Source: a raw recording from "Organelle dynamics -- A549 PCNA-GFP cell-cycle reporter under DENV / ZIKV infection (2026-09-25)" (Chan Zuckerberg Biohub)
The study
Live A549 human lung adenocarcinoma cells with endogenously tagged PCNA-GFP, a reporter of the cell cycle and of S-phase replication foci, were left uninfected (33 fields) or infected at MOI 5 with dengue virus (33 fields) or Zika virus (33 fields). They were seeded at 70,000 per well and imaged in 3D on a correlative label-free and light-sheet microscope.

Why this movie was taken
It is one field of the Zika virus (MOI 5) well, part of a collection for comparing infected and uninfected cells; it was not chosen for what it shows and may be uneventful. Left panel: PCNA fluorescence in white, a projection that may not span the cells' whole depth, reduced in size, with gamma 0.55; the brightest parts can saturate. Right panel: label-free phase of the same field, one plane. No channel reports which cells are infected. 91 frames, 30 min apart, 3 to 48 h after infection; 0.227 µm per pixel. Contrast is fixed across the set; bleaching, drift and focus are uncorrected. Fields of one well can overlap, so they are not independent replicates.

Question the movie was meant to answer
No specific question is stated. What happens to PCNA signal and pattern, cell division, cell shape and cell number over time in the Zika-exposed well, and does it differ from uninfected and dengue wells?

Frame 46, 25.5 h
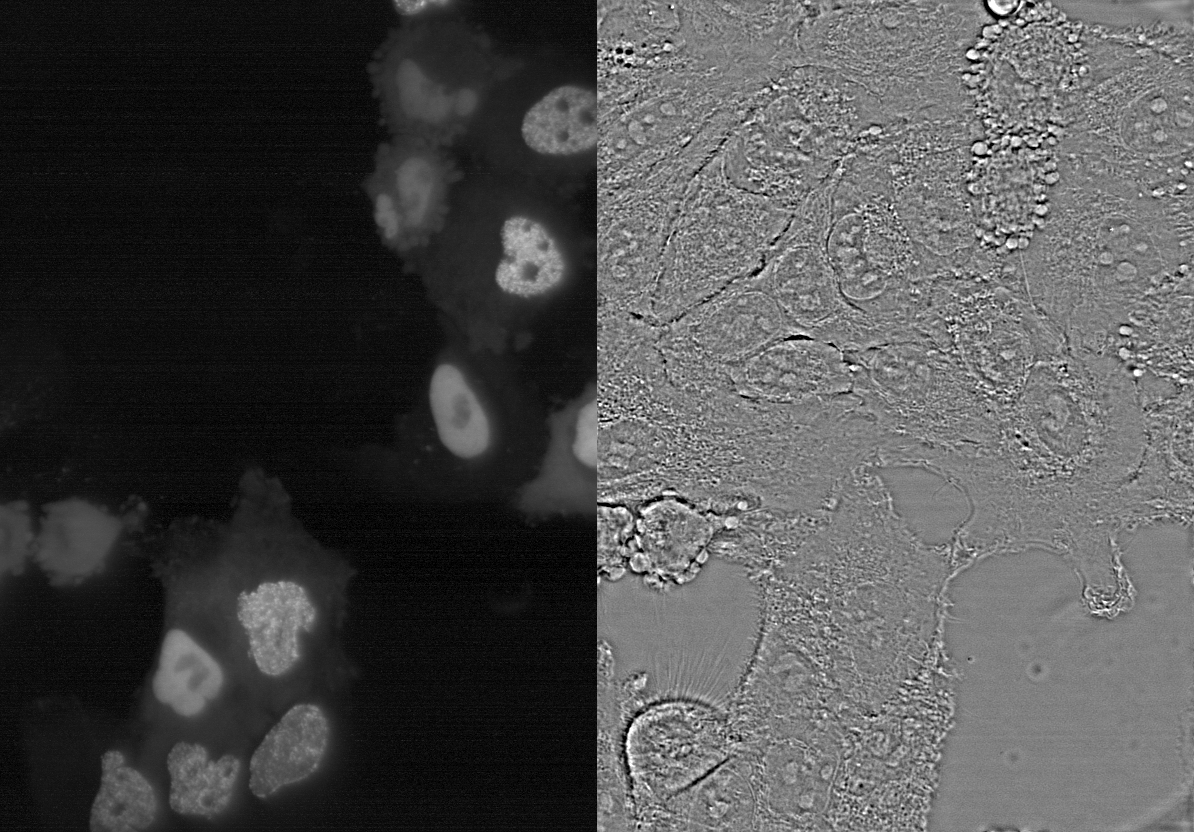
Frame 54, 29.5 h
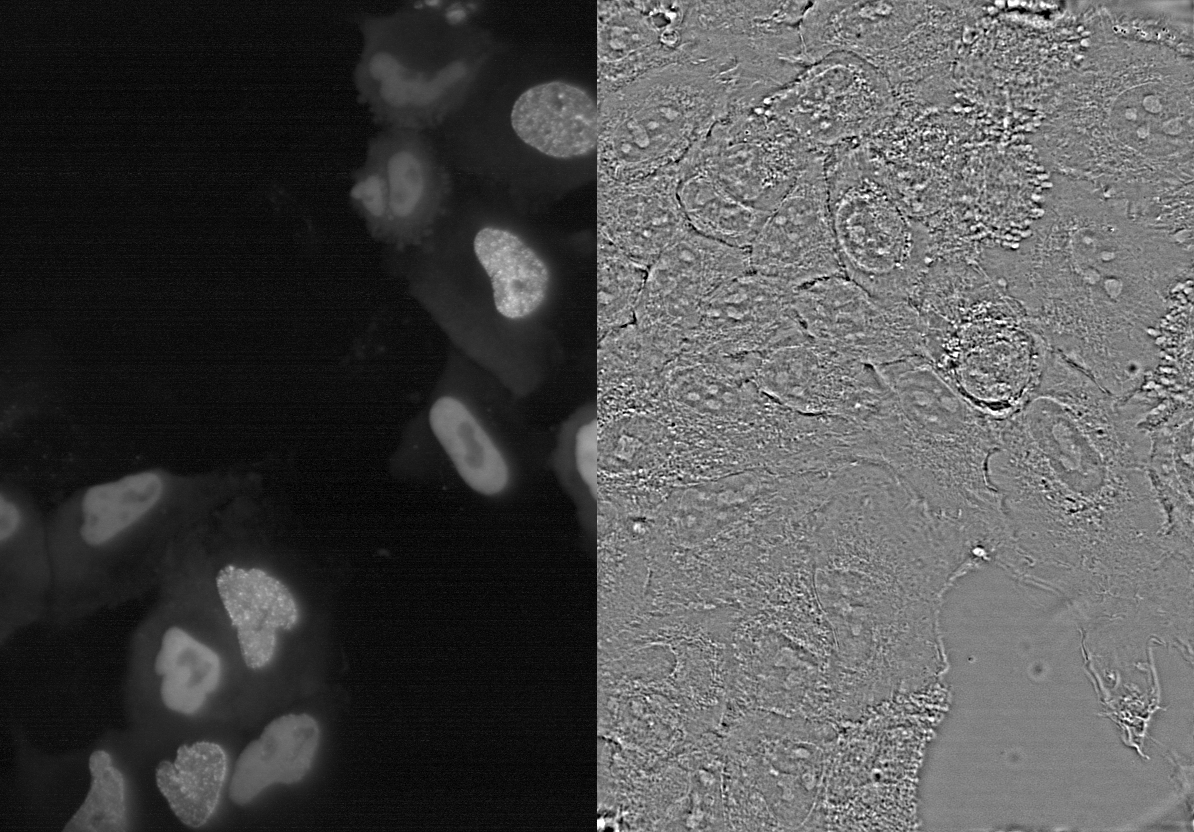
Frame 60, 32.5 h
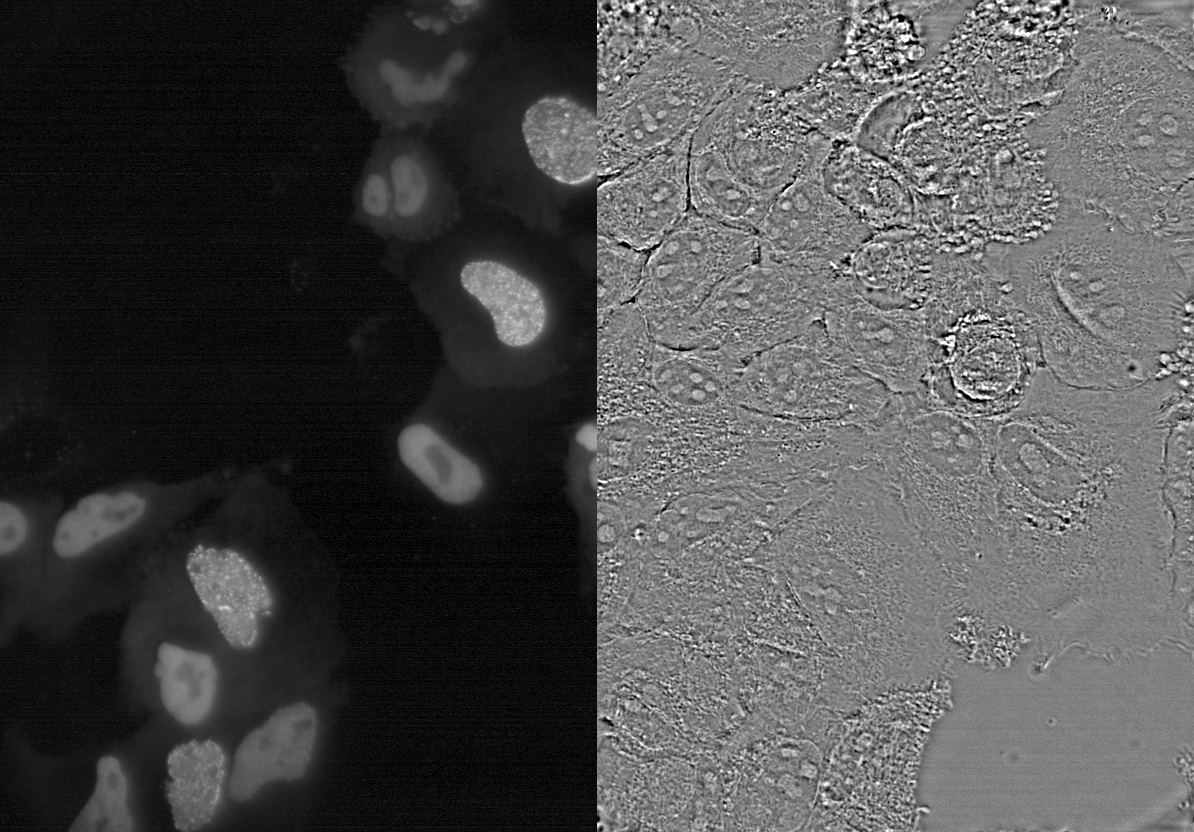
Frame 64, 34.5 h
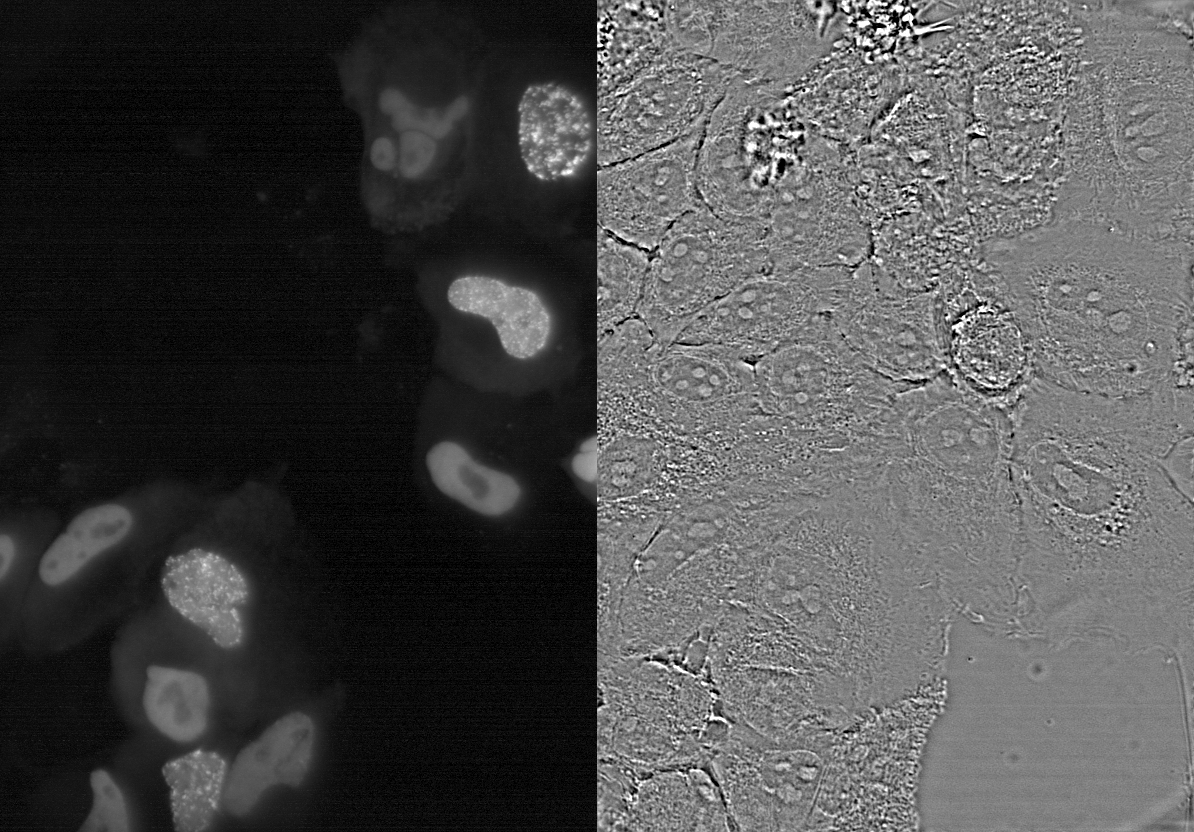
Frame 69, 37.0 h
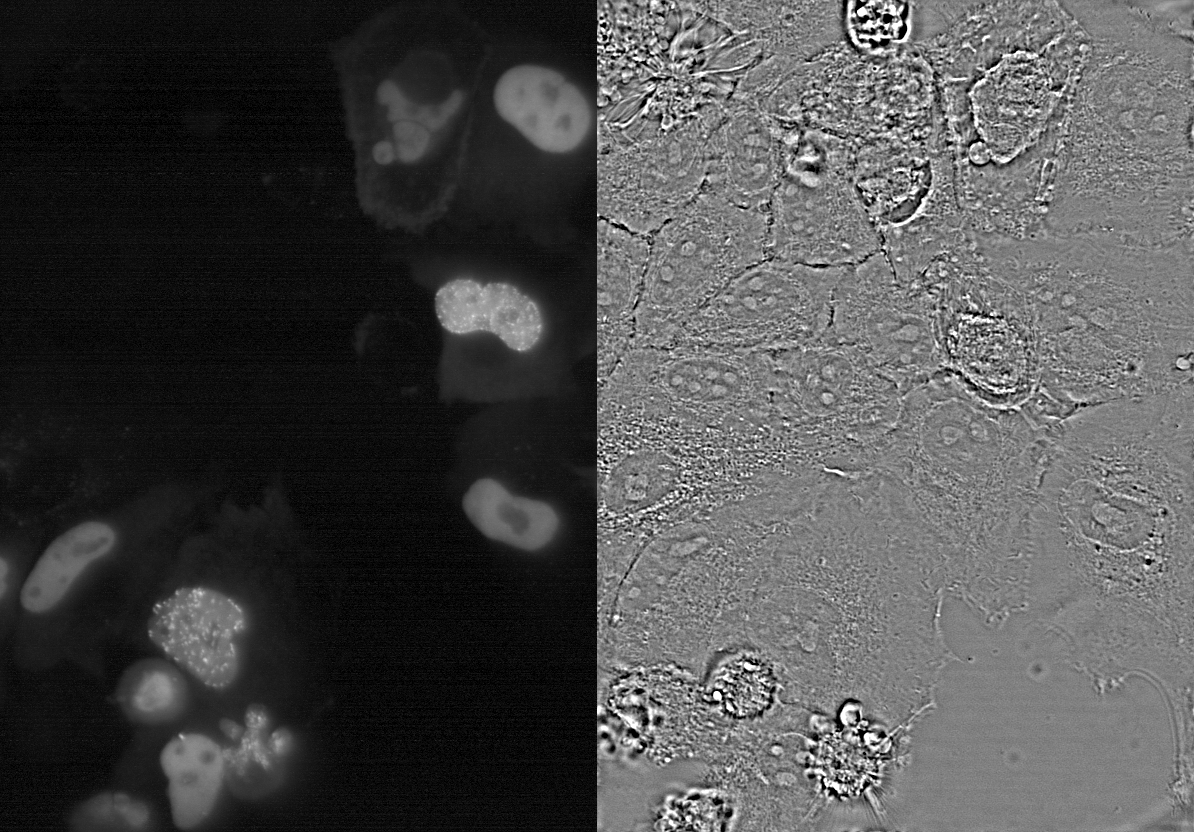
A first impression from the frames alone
S-phase entry appears to stop after 24 h while S completion and mitosis continue, with a single late entry at 44 h. Seen: five daughters born at 10.5-15.5 h formed PCNA foci about 4.5-10.5 h after birth, the last at about 24 h. I then see no tagged nucleus starting foci for about 20 h, until the elongated cell at 44 h. The visible far-left daughter stays smooth about 22 h and the 18 h daughters never show foci. Nuclei already in S still finish, and mitoses occur at 25.5, 38.5 and 41 h. Inference: the G1-to-S step may become restricted in mid-movie while later steps stay open, which 'no uniform cycle block' would hide. Crowding, slow-cycling sublineages and small numbers are serious alternatives. The latest-born cells are followed for less than 10 h, so they weigh little.

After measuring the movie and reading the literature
A likely chance lull in new DNA copying
In this small Zika-well field none of 11 tracked cells began copying DNA between about 24 and 44 hours, but 2 of 8 did in another Zika field and only 1 of 11 did in one uninfected field, so a small-number lull explains it better than a viral block.

The first reader noticed that tagged cells in this Zika-well field stop starting S phase at about 24 h, while cells already in S finish and divide, until one elongated cell starts at 44 h. As a description of this field it holds: 0 of 11 at-risk cells enter between 24.5 and 43.5 h. Nuclear granularity jumps sharply at S entry; entries fall at about 5, 7.5, 13, 15, 20 (twice), 22.5 and 24 h, then none until frame 83 (44 h), where the elongated nucleus turns speckled in one frame. The far-left and 18 h daughters show no foci at zoom while neighbours do. A jump at 37 h is a dying cell.

The tests that would establish a viral cause, infection staining, p21 or phospho-Rb, measured density and the full set of fields, cannot be run here. What can be tested counts against a stop. In Zika field 0247, 2 of 8 at-risk cells enter: a nucleus smooth since birth at about 7 h at 31.5 h, later reaching mitosis, and a fragmented nucleus at 42 h. Field 0232 lost its cells.

An uninfected field is almost as quiet. In 0347, 1 of 11 cells enters (30 h, after at least 27 h smooth), then none to 48 h, while mitoses continue. The other uninfected fields have 6 of 8 and 3 of 7.

Some numbers go against my reading. Pooled controls predict 4.2 entries in the main field (P of zero 0.016), or 2.4 without three abnormal cells (P 0.09). Pooling both scoreable Zika fields gives 2 entries in 218 cell-hours versus 10 in 306.5, P about 0.07 by hand. But sisters enter together, the window was chosen afterwards, exposures were hand-curated, and uninfected 0347 differs from its own controls at P 0.025. At the 0347 rate, itself from one event, zero in the main field has P 0.39.

I therefore favour a small-number lull on variable G1/G0 length (about 70%), a background reported for unperturbed cultures (abstracts only). A lower S-entry rate in infected cells is not excluded (about 20%): some non-entering nuclei are indented, which might reflect the one-sided viral compartments described in A549, but nothing here marks infection. Missed foci from the reduced projection are unlikely, since foci are resolved in the same frames; loss of cells at the field edge does add to the small number. The nearest opened paper, PMC5464964, establishes the readout, not this result. No paper accompanies the data, and dengue was not examined.

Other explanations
A. Zika lowers the G1/S rate in individually infected cells, without a stop: about 20%. For: 2 of 19 versus 10 of 26 cells, and several non-entering nuclei are bean- or horseshoe-shaped around a cleared area (link to infection is inference). Against: 0247 alone is 0.022 per cell-h versus 0.033 (P 0.46), and one of its entries is in a grossly deformed nucleus; no infection marker.
B. Crowding closes the restriction point: about 5% as sole cause, likely a contributor. For: the monolayer fills in. Against: uninfected 0092 looks confluent in phase yet 6 of 8 cells enter. Density was judged by eye, not measured.
C. Failed mitosis leaves non-cycling daughters: plausible for 3 of 11 cells (two 18 h daughters, right-edge cell), not for the far-left pair.
D. Projection, bleaching, focus or missed fine foci: under 3%. The projection may not span full depth and is reduced in size, so very fine or out-of-range foci could be lost; but onsets here are nucleus-wide, neighbours' foci are resolved in the same frames, and a new onset is seen at 44 h. Cropping at the field edge removes at-risk cells and does contribute to the small number.
E. A well-wide block opening at 44 h: under 2%, contradicted by 0247.

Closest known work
Nearest opened: PMC5464964 (passages): endogenous fluorescent PCNA scores G1, S, G2 and exit to quiescence in single cells; contact inhibition lowers PCNA in several lines. Same readout; different cells, no virus.
PMC9093132 (opened, passages): Zika-infected neural progenitors do not activate G1/S or G2/M DNA damage checkpoints and enter unscheduled mitosis. Different cell type, no S-entry timing in the passages read.
PMC13288479 (opened, passages): Zika replication vesicles cluster on one side of the nucleus in A549. Same cell type; possible link to indented nuclei; no S-entry result in the passages read.
Not opened, abstracts only: PMC5133962 (states Zika induces cell-cycle arrest and apoptosis in neural progenitors), PMC5364389 and PMC8703172 (spontaneous p21-linked G1 arrest and variable G0 in unperturbed cultures).
Left as new: nothing established; only the untested cell-by-cell slowing in rival A.

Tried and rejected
First segmentation returned no output and was replaced. Automatic onsets at 37 h (main), 30.5 and 38 h (0232) were rejected as dying cells on viewing; an entry at 24-24.5 h in 0232 is real but falls at the window's start. The two 42 h tracks in 0247 were counted as one fragmented nucleus. The right-edge lobes were checked as a missed S entry and are a smooth, then fragmenting, nucleus. The 44 h event was checked for apoptosis: phase shows an intact nucleus in a spread cell. A longer S phase in a few main-field nuclei (about 25 h in the lobed one, versus about 12-16 h in controls) was noticed but not tested; that nucleus is atypical.

